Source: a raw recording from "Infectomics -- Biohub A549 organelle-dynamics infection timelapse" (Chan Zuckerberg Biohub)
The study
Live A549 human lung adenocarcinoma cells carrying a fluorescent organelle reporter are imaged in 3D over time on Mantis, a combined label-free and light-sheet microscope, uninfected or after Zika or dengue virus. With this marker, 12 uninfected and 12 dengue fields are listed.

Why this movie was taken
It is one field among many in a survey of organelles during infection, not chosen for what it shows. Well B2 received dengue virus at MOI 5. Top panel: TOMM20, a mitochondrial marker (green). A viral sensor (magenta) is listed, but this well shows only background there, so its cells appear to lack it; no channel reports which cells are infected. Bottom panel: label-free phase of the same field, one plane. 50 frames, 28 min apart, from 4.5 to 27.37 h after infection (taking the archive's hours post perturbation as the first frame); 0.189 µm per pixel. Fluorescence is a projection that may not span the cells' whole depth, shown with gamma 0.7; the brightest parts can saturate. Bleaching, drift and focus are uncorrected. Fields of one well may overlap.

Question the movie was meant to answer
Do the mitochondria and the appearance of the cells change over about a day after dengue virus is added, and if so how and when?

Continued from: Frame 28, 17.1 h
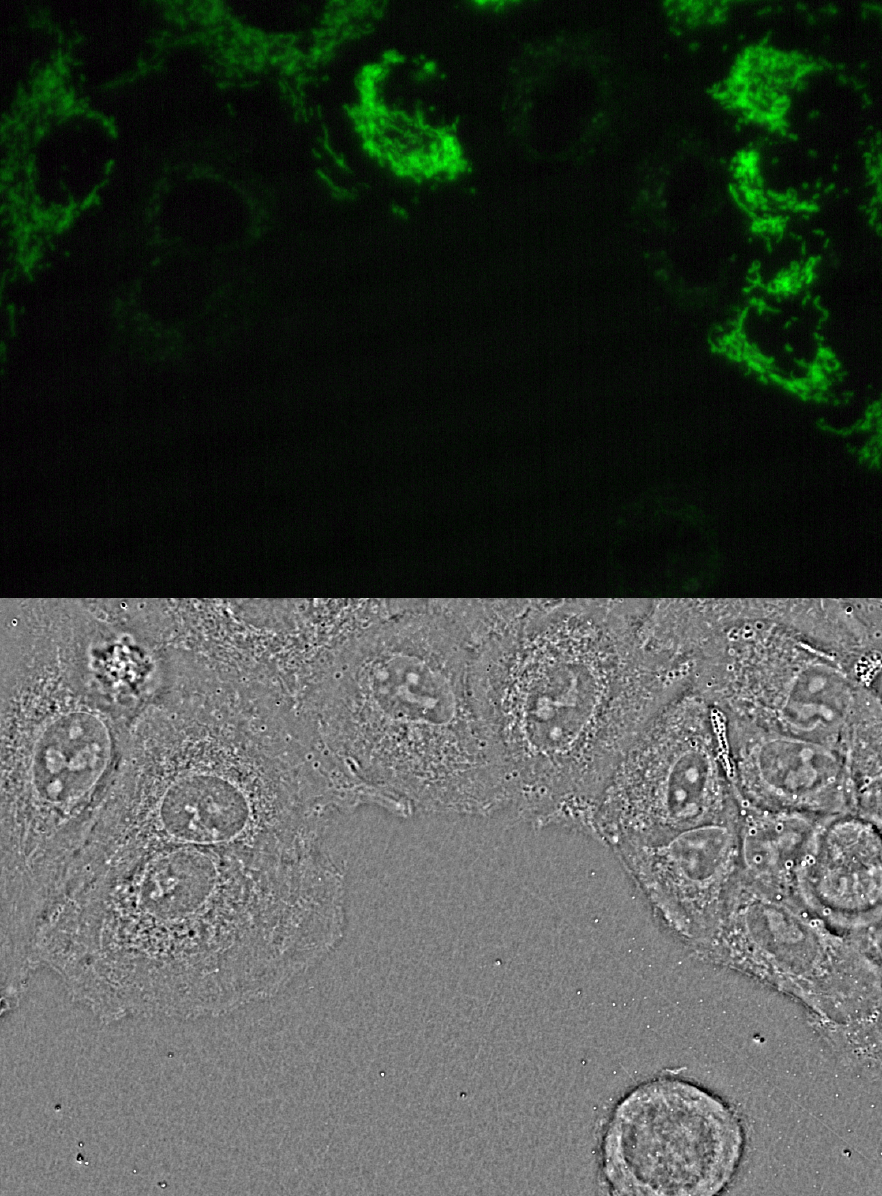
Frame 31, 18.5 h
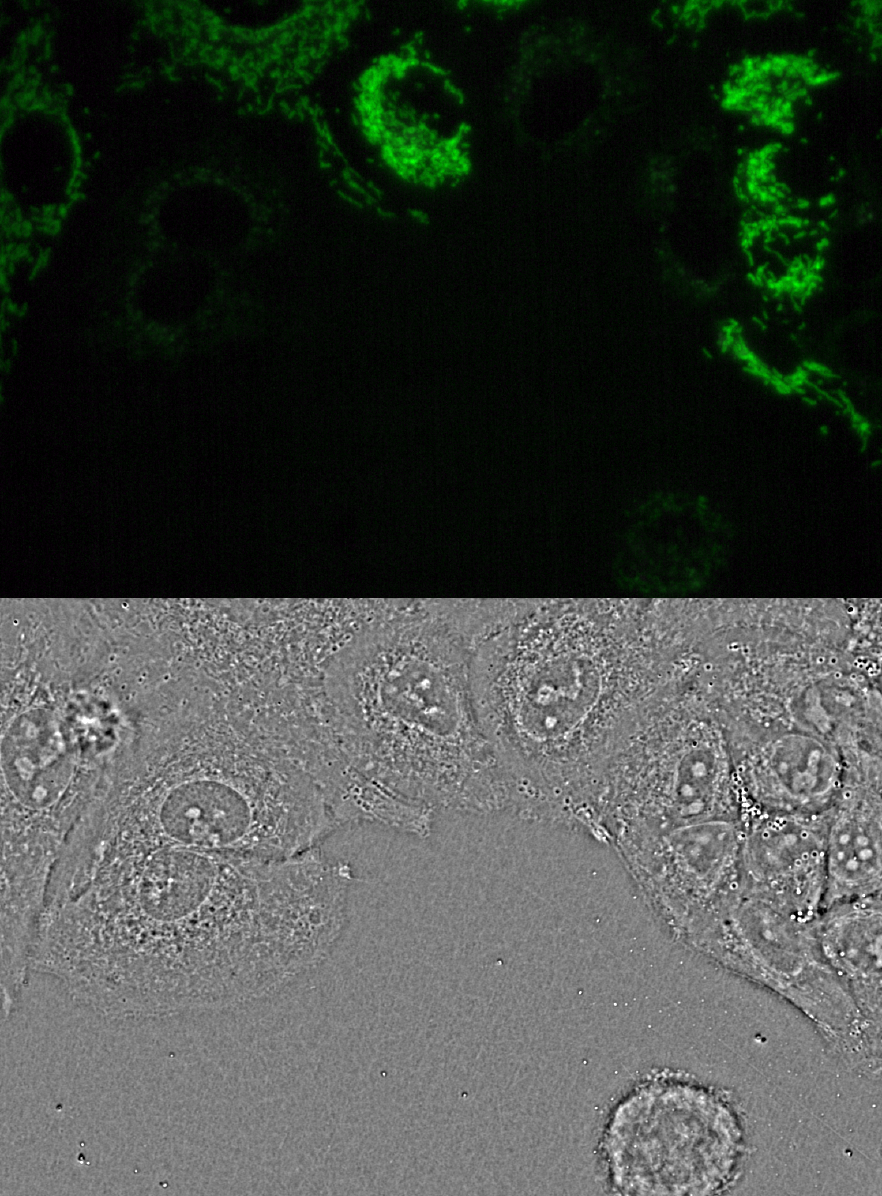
The reporter-dim cell that rounded in the right island divides, confirming mitosis. By 17.6 h two bodies occupy its place, separated by a dark cleft. By 18.5 h both are flattening against their neighbours and the upper one shows clear nucleoli, so at least this cell, of unknown infection status, completes division 18 h after virus addition.

The lower daughter of the earlier division stretches along the island's free margin. Its mitochondria leave the upper side of their ring around the nucleus and line up as long tubules parallel to that edge, mostly from 18.0 h. Cell elongation with transport along aligned microtubules probably explains this. The middle cell forms a branched cage of long tubules by 18.0 h, with shorter-looking pieces by 18.5 h; fission or a focal shift could explain one such frame.

The upper cell's crescent extends further round its nucleus, so its polarised arrangement is partly reversing. The lone cell stays round but becomes rougher at its edge, probably by blebbing or ruffling. No shared viral pattern emerges.

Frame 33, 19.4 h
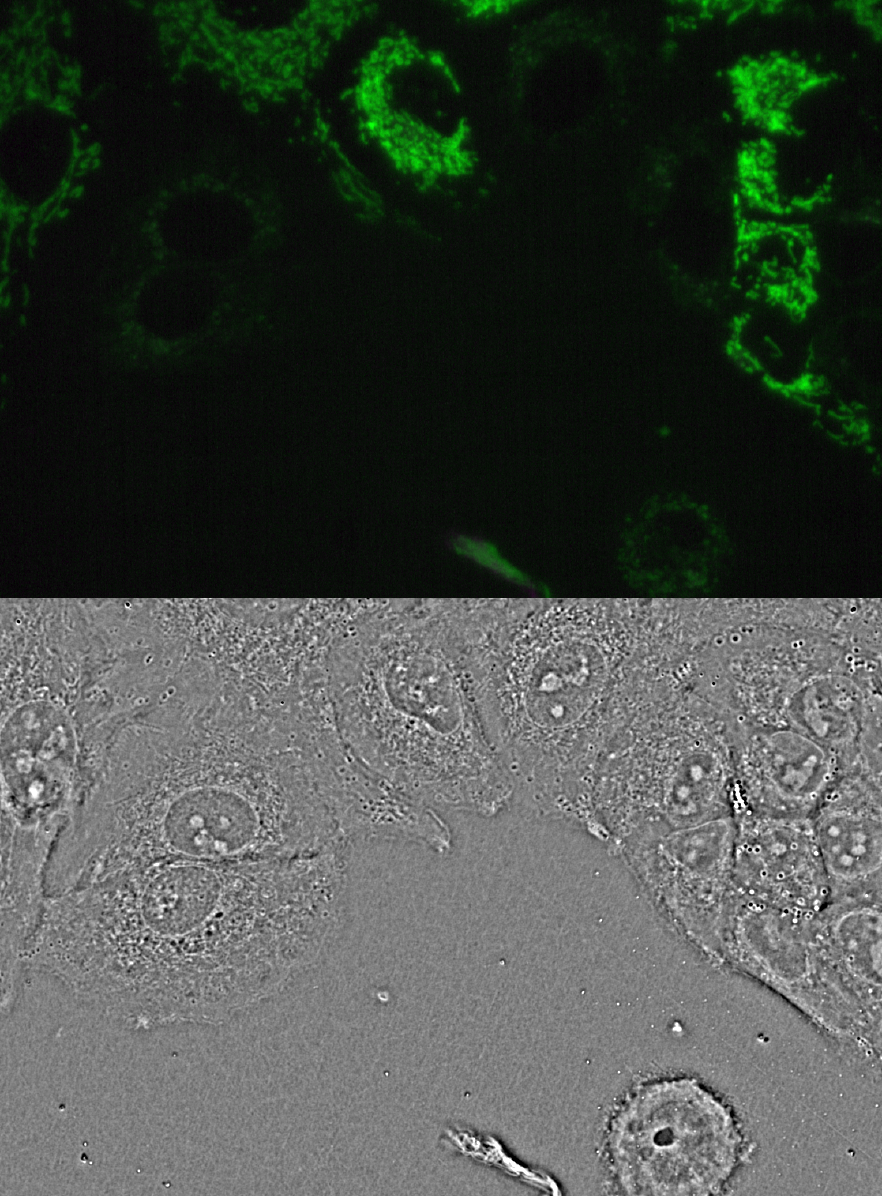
The lower daughter in the right island partly reverses its stretched arrangement. At 18.5 h its TOMM20-labelled tubules lined the free margin in one long bundle; by 19.4 h the bundle has split into an arc that curves round the marginal side of the nucleus and a separate tuft farther along the edge. The change comes mostly after 19.0 h, which suits transport or cell reshaping. Some mitochondria here and beside the far-left nucleus look short or looped. Looped forms occur under stress, but one frame with a possible focal shift cannot establish that.

The middle cell keeps a branched cage that fills its squared-off body, so the shorter pieces at 18.5 h did not begin lasting fragmentation.

The lone round cell develops a dark central body, small at 19.0 h and larger by 19.4 h, probably a vacuole. Because this cell was abnormal from the start, the virus need not be the cause. The dark granular body now overlaps the far-left nucleus without respreading, still fitting a dead fragment. The smooth new fibre below glows in both fluorescence channels, so it is probably autofluorescent debris, not viral-sensor signal.

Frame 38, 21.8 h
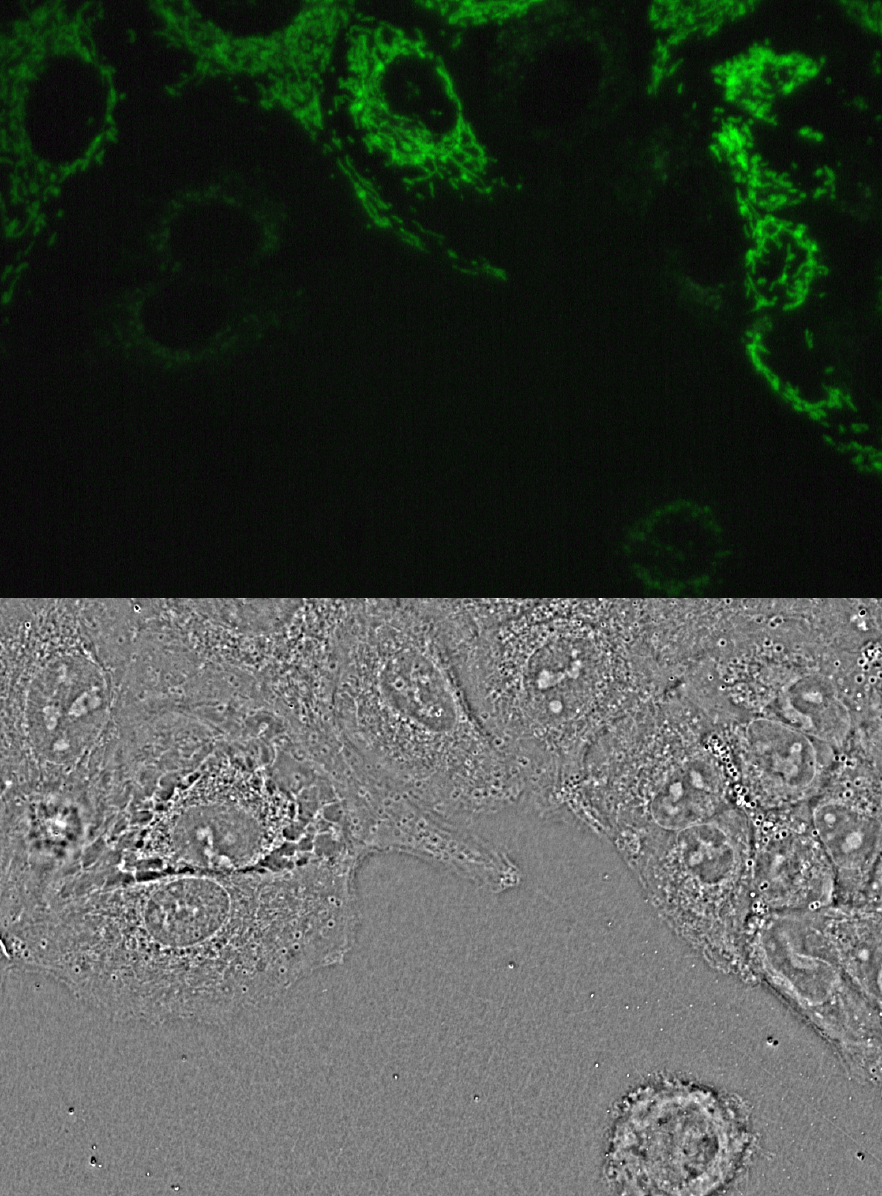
The middle cell of the left-hand group, which is reporter-dim, shows the first marked cytoplasmic change. Dark spaces appear along its lower boundary by 20.4 h, and by 20.8 h they surround a condensed, granular zone around the nucleus, crossed by thin strands. They could be vacuoles, perhaps swollen ER or endosomes, or gaps left as cytoplasm contracts. The nucleus and nucleoli persist without rounding, which argues against mitosis or completed death. Virus-induced stress is possible, but the neighbour below lacks this change. The dark granular body lies against this cell's edge as the spaces open, so contact with a dead fragment is another possible trigger.

The upper cell's crescent opens into a near-complete ring with long outward tubules by 21.8 h, so its clustering was reversible. Beside it, the dimmer bright cell whose nucleus lies at the frame's upper edge, separate from the left-hand bright cell, lengthens a narrow process along the free margin; its mitochondria line up toward the tip, probably along microtubules. In the right island, the lower daughter's tubules again hug the free margin, and the middle cell keeps its tubular cage.

The lone cell's dark body is gone by 19.9 h, so it was transient.

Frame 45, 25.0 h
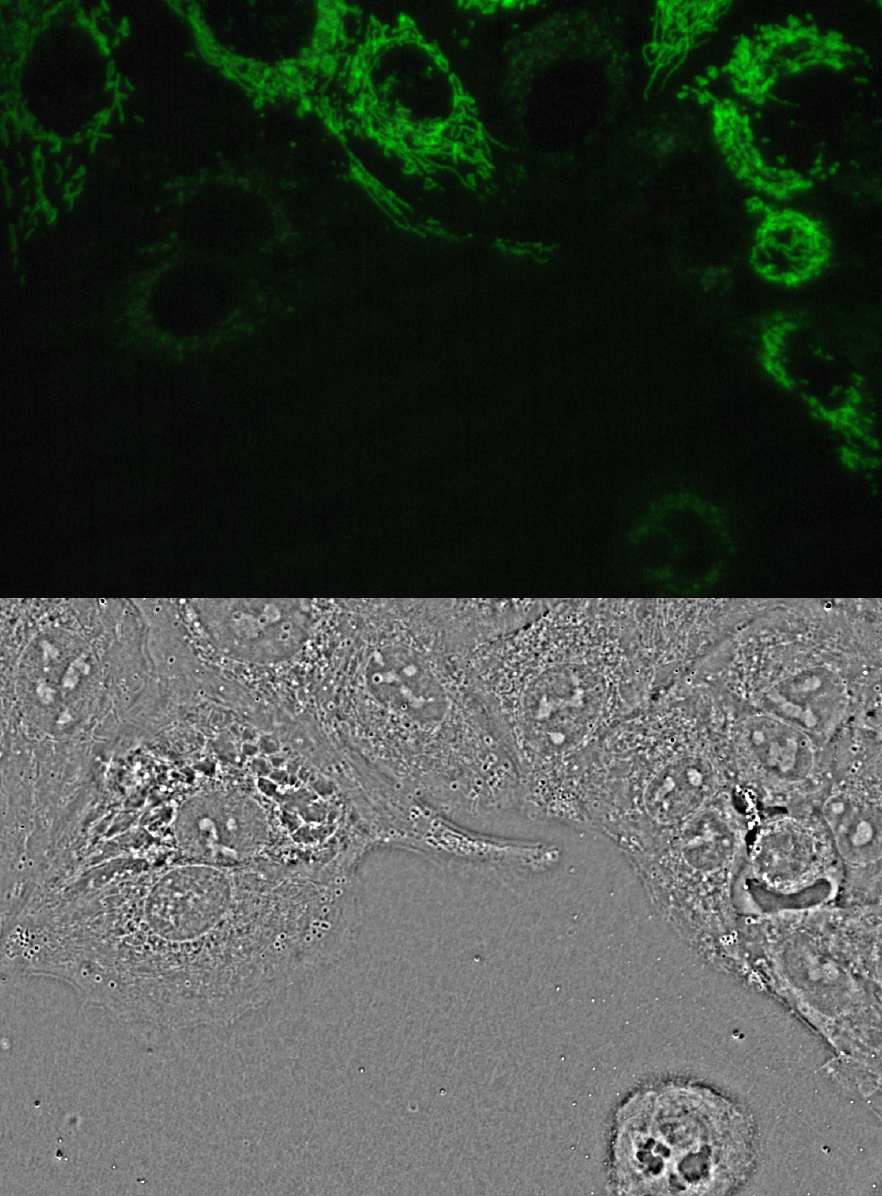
The middle cell of the right island now shrinks to a ball. Its TOMM20 cage closes into a compact ring by 22.2 h, while the cell still looks flat with a nucleus at 23.2 h. By 24.1 h the body is round, with dark spaces above, beside and below it, and those below form one smooth crescent by 25.0 h. Its mitochondria remain curved tubules, unlike the scattered pieces in the cell that rounded at 8.7 h, and a nuclear outline with a nucleolus-like spot still seems visible inside. Both argue against mitosis, leaving stress contraction, or engulfment by a neighbour (entosis), which can leave such a crescent.

In the left-hand middle cell, the web of dark spaces round the nucleus persists. It looks fainter at 23.2 to 23.6 h and bolder again from 24.1 h, which a focal shift could explain; its lasting, strand-crossed form favours vacuoles over a simple gap. Nucleoli persist, so it is not clearly dying. The lone cell's dark lobed bodies, seen from 22.2 h, now persist and indent its faint mitochondria, probably as vacuoles. Dengue could contribute, but other bright cells keep tubular networks without vacuoles.

The upper-edge cell's process keeps lengthening to about 24.6 h, with long mitochondria running nearly to its tip.

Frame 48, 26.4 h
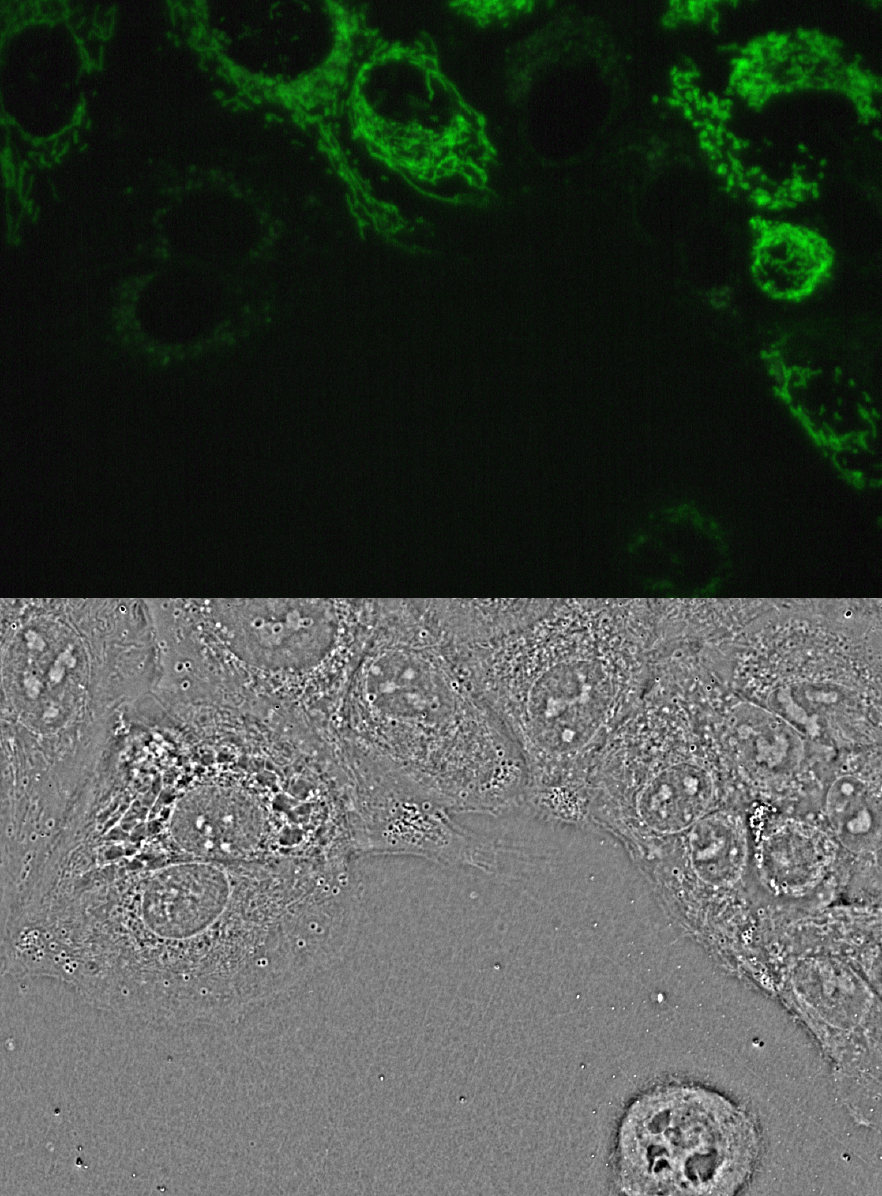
The upper-edge bright cell withdraws its narrow process, fastest between 25.0 and 26.0 h. The isolated mitochondria near its tip shrink to a small tuft by 25.5 h and are gone from there by 26.0 h, while cytoplasmic granules gather nearer the base. Cortical contraction and inward transport probably explain this; a thin, striated margin remains.

The rounded cell in the right island still has not divided. The dark crescent beneath it narrows at 25.5 h and closes by 26.0 h, apart from small remnants, while its cage of long tubules persists. More than two hours without division makes mitosis less likely still and favours contraction followed by partial respreading of it or its neighbours; entosis remains unproven.

Just above it, mitochondria in one arm of the bright crescent change from a dense band to separate short rods and dots, clearest at 26.0 to 26.4 h. Neighbours keep long tubules, so local fission is plausible, as is a focal shift, and dengue or ordinary stress could drive fission. The vacuolated cell keeps its vacuoles and nucleoli, so it is altered but not visibly dead.

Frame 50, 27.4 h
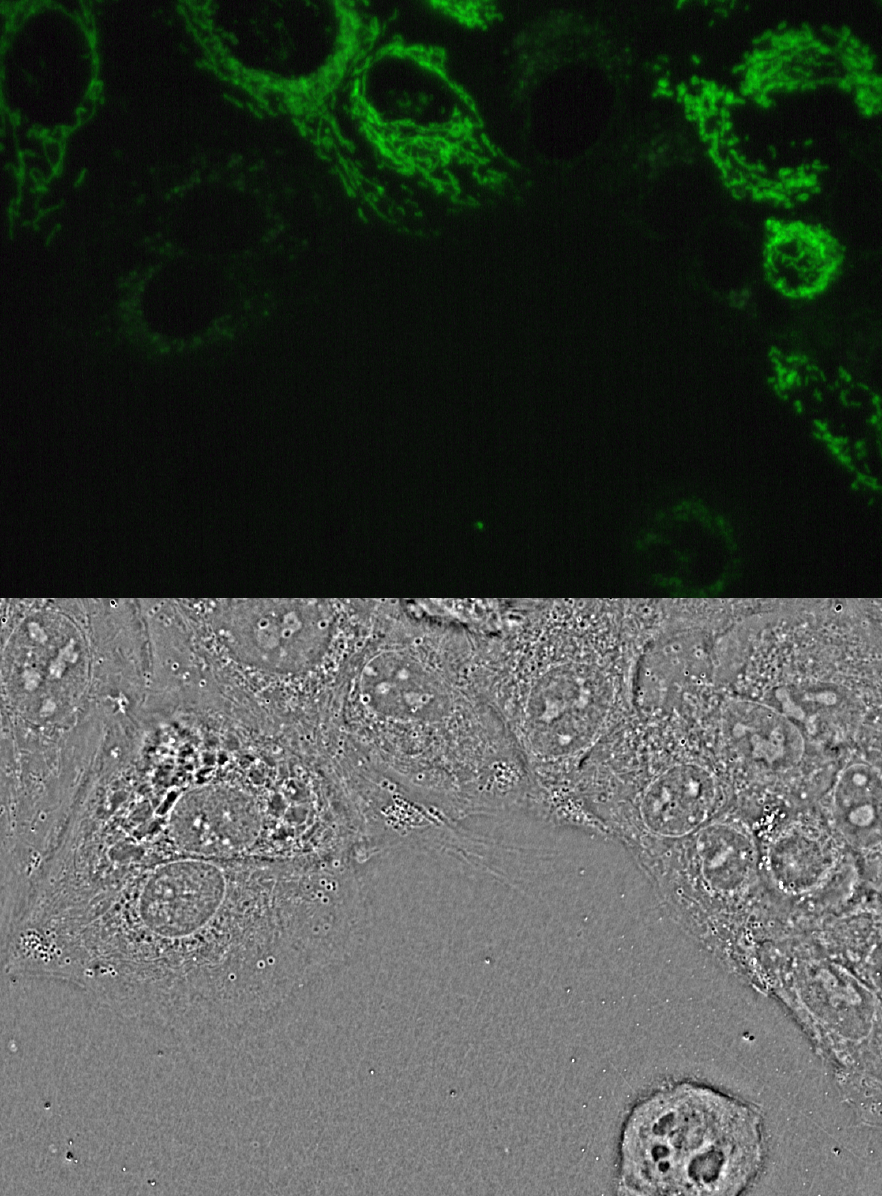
Mitochondrial fragmentation stays local and partly reversible as the movie ends. In the right island, the bright crescent's arm still holds short rods and dots at 26.9 h, but by 27.4 h it again contains longer, more continuous tubules. Renewed fusion could explain this, as could a focal shift. The lower daughter goes the other way: the tubules along its margin become separate short pieces by 27.4 h, in one frame only.

The rounded cell keeps its tubular TOMM20 cage and still does not divide, now over three hours after rounding, making ordinary mitosis unlikely. The upper cell sends tubules toward its free margin. The left-hand middle cell's vacuoles look coarser above its persisting nucleus, and the lone cell, still vacuolated, becomes more angular.

By 27 h, the movie shows late vacuolation and rounding in individual cells, but no shared, sustained mitochondrial change. Without an infection readout, neither can be assigned to dengue.

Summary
A549 cells keep a TOMM20-labelled mitochondrial network that fusion, fission and microtubule transport constantly reshape. From 4.5 to 27.4 h after dengue addition, that network changed mainly with each cell's shape and division. Reporter-bright cells began with short rods and tubules packed beside the nucleus, which spread outward as the cells flattened. Several cells most likely divided between 5 and 10 h, and a reporter-dim cell divided at about 17.6 h. One bright cell scattered its mitochondria into short pieces as it rounded at 8.7 h, and its daughters had respread by 10.1 h. From 12 to 22 h mitochondria gathered, polarised and lined free margins, but these arrangements repeatedly reversed: the upper cell's crescent at 17.1 h was a near-complete ring by 21.8 h. A bright cell at the upper edge extended a mitochondria-filled process until about 24.6 h and withdrew it by 26.0 h. Late changes were confined to individual cells. One reporter-dim cell vacuolated from 20.4 h, the lone round cell from 22.2 h, and a right-island cell rounded by 24.1 h without dividing. Short mitochondrial pieces at 26.4 to 27.4 h were local and partly reversible.

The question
The movie answers this partly. Mitochondria and cell appearance do change, but the bright cells share no sustained elongation, fragmentation or collapse. Traced tubule segments in the upper and neighbouring process-bearing cells averaged about 2.1 µm at 12 to 17.6 h and 2.9 µm from 18.5 h, but segments there were at least as long at 10 to 11 h and focus sharpened from 20.4 h, so this is weak evidence for elongation. Segments in the right island stayed near 2.5 µm, and two uninfected fields stayed at about 2.4 to 2.8 µm. Lasting changes in appearance begin after about 20 h in a few cells, shown by vacuoles around one nucleus at 21.8 h and in two cells at 27.4 h. Both vacuolated cells are reporter-dim, so their mitochondria are poorly read. No comparable web of vacuoles was seen in late frames of those uninfected fields, where cells also kept dividing, so a viral contribution is possible. It is not shown: no channel identifies infected cells, the fields compared are few, and focus and projected depth may vary.

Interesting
1. Two reporter-dim cells build large vacuoles, one round a persisting nucleus and one in the lone cell. Swollen ER or endosomes would suggest ER stress, a paraptosis-like response or disturbed trafficking; the first cell also lies against a probable dead fragment as its spaces open. The vacuolation is fairly certain; its origin and viral cause are not. ER and endolysosomal markers, viral-protein staining and more uninfected fields would test this.

2. A right-island cell stays round for over three hours with a compact cage of tubular mitochondria and an apparently intact nucleus, and a dark crescent beside it opens and closes. Contraction is likelier than mitosis; entosis is possible with low confidence. Membrane and chromatin labels in 3D would distinguish these, and ROCK inhibition would test contractility.

3. Mitochondria in the lower daughter alternate between a ring round the nucleus and a line along the free margin: a ring at 17.1 to 18.0 h, a line at 18.5 h, a broken arc at 19.4 h and a line again by 20.8 to 21.8 h. They may follow microtubules and supply ATP at the edge. The rearrangement is fairly certain, its purpose speculative. Microtubule and ATP reporters, with Miro1 depletion, would test it.

